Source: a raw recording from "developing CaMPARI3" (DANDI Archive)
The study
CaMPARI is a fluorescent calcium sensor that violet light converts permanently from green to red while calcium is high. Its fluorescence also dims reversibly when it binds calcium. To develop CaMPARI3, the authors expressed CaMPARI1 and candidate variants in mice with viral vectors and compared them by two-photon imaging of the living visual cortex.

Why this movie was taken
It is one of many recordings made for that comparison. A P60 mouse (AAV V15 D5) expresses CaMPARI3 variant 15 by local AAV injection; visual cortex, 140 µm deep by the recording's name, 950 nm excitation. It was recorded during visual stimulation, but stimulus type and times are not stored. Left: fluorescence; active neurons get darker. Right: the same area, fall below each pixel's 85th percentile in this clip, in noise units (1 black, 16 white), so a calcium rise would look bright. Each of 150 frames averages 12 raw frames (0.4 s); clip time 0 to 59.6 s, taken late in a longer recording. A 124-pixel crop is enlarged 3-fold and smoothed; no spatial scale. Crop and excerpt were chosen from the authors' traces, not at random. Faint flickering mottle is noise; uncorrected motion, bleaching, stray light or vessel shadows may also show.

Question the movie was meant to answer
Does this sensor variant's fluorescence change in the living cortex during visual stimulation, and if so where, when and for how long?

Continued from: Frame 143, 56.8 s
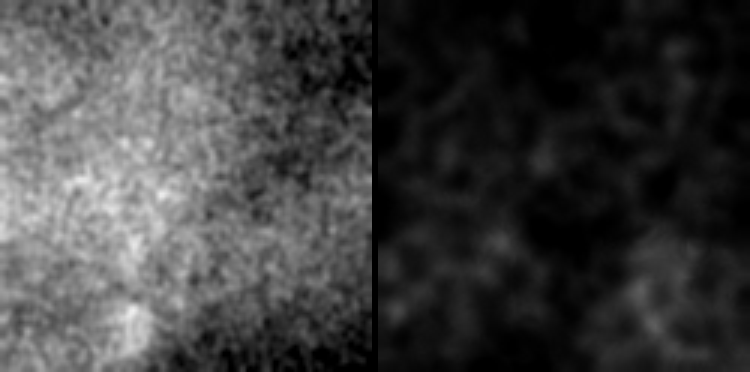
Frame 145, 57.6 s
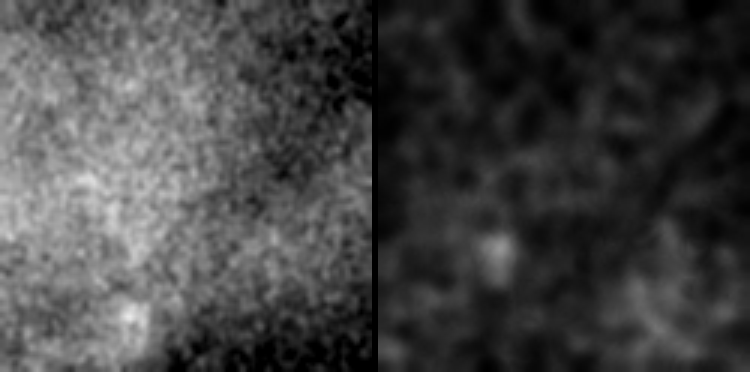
The small recurring site above the bright structure by the lower margin, probably a soma or thick dendrite, develops its new dip fully. Its deficit rises clearly above its surroundings at 57.2 s, then becomes more compact and slightly deeper by 57.6 s, with a short lower tail. Renewed firing would do this, as calcium entering faster than it is cleared moves more sensor into its dim form. So far the dip is shallower than the one near 35 s.

The wider tissue also dims a little more and more evenly, including the upper part, perhaps as neuropil takes up calcium. This time the site falls almost together with the field rather than a second behind it, and about 11 s after its last onset, which again fits a repeating cause such as visual drive.

The far lower deficit deepens slightly and changes outline; it is broad and lies over neuropil, so shared activity or shading fits it better than one cell. Paired oblique streaks in the sparsely labelled band are near the noise, and the tissue shows no matching sideways shift. Recovery is not yet seen.

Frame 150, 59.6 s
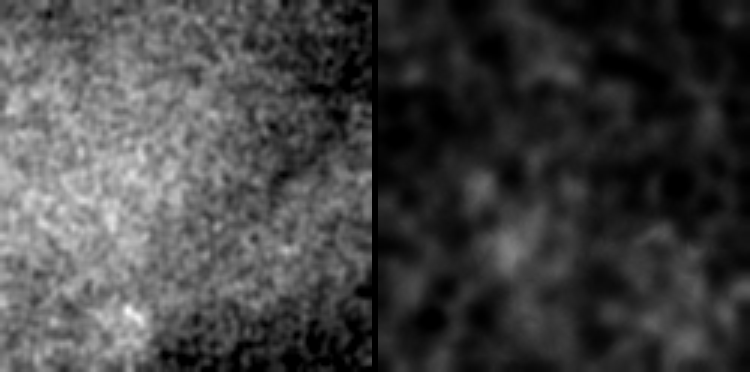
The small recurring site, probably a soma or thick dendrite, eases only slightly and then deepens again before the clip ends. Its deficit lessens by about a tenth to 58.4 s, then grows from 58.8 s, and by 59.6 s it is at least as deep as at 57.6 s, broader and with an oblique upper extension. Firing that slackens and resumes could do this, with calcium entry again ahead of clearance; the small dip and rise are also not far above noise. Recovery is not seen, so this dip's length stays unknown.

A weaker deficit above the site, present since 57.2 s, persists and deepens slightly by the end, perhaps another active process or the local neuropil. The surrounding dimming does not lift.

Across the clip, this site is dim on six occasions: at the start, and in five dips about 12 s apart that last about 4 to 10 s when recovery is seen. The third of these is by far the deepest. Tissue structures stay in place through them, so movement is an unlikely main cause and variant 15 probably reports calcium there. The regular spacing suits a repeated visual stimulus, but without stimulus times the clip alone cannot prove it.

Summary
Neurons and processes in mouse visual cortex express CaMPARI3 variant 15. When calcium enters during firing, calcium-bound sensor dims; as calcium is cleared and released by the sensor, it brightens. The labelled tissue is mostly diffuse, probably intermingled dendrites and axons. One compact site, perhaps a soma or thick dendrite with a hook-shaped process leading away, dims repeatedly. It is already dim at 0.0 s and recovers by about 3 s. Later dips run from about 10 to 15 s, 22 to 26 s, 33 to 43 s and 46 to 51 s, and from 57 s to the clip's end, where the site is still dim. The dip near 35 s is the deepest, about 24% below the site's upper level against 12 to 14% for the others, and the longest. The wider tissue is also dim at the start and then dims by about 5 to 8% from near 9, 21, 32, 45 and 56 s, together with the site or up to about a second and a half before its local dip. Structures stay in place to within about one original pixel, and most rings and processes that seem to come and go are noise or lasting features.

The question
Yes: variant 15 fluorescence changes, most convincingly at one small site, and by more than the surrounding tissue. The 37.2 s frame shows the deepest such deficit still at full local depth; recovery by about 43 s argues against bleaching, and the unmoved neighbouring structures argue against sideways movement. A small depth change is not excluded. Completed dips last about 4 to 10 s, with onsets about 12 s apart.

The timing is probably visual. Earlier CaMPARI imaging of mouse visual cortex showed gratings for 4 s followed by 8 s of blank screen, a 12 s cycle (PMC6202339). A second recording of this mouse, at 160 µm, dims every 12 s at matching times after its start, although the two clips lie some 250 s apart in their recordings, and two CaMPARI1 recordings checked from other mice follow the same timing; a third, of uncertain animal, dims about a second later. A spontaneous rhythm would not line up that way. Stimulus times are not stored, so this remains an inference. The diffuse dimming alone is not reliable evidence of calcium: in layer 2/3 of visual cortex, calcium-insensitive GFP also dims when gratings appear, because of blood (PMC12119086).

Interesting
The same site gives dips of very different depth and duration. If successive stimuli differed in direction, as in the published protocol, this could reflect tuning, with one direction preferred; otherwise, adaptation or arousal could vary firing. I am fairly sure of the difference, but not of its cause. Aligning many repeats to stimulus identity, pupil size and running would test it.

Dimming of the wider tissue is as regular as the local dips and often slightly ahead of them. It is stronger where labelling is brighter, so uniform stray light does not explain all of it. Neuropil calcium and blood-volume changes both remain. Confidence is low. A co-expressed calcium-insensitive fluorophore would separate these.

The deepest dip holds for about 4 s and then recovers over 5 to 6 s, from about 37 to 43 s, later and more slowly than the surrounding tissue. Prolonged firing, slow calcium clearance or slow sensor unbinding could explain this. Confidence is moderate for the slow return and low for its source. Simultaneous electrical recording, plus sensor kinetics measured in slices, would distinguish them.

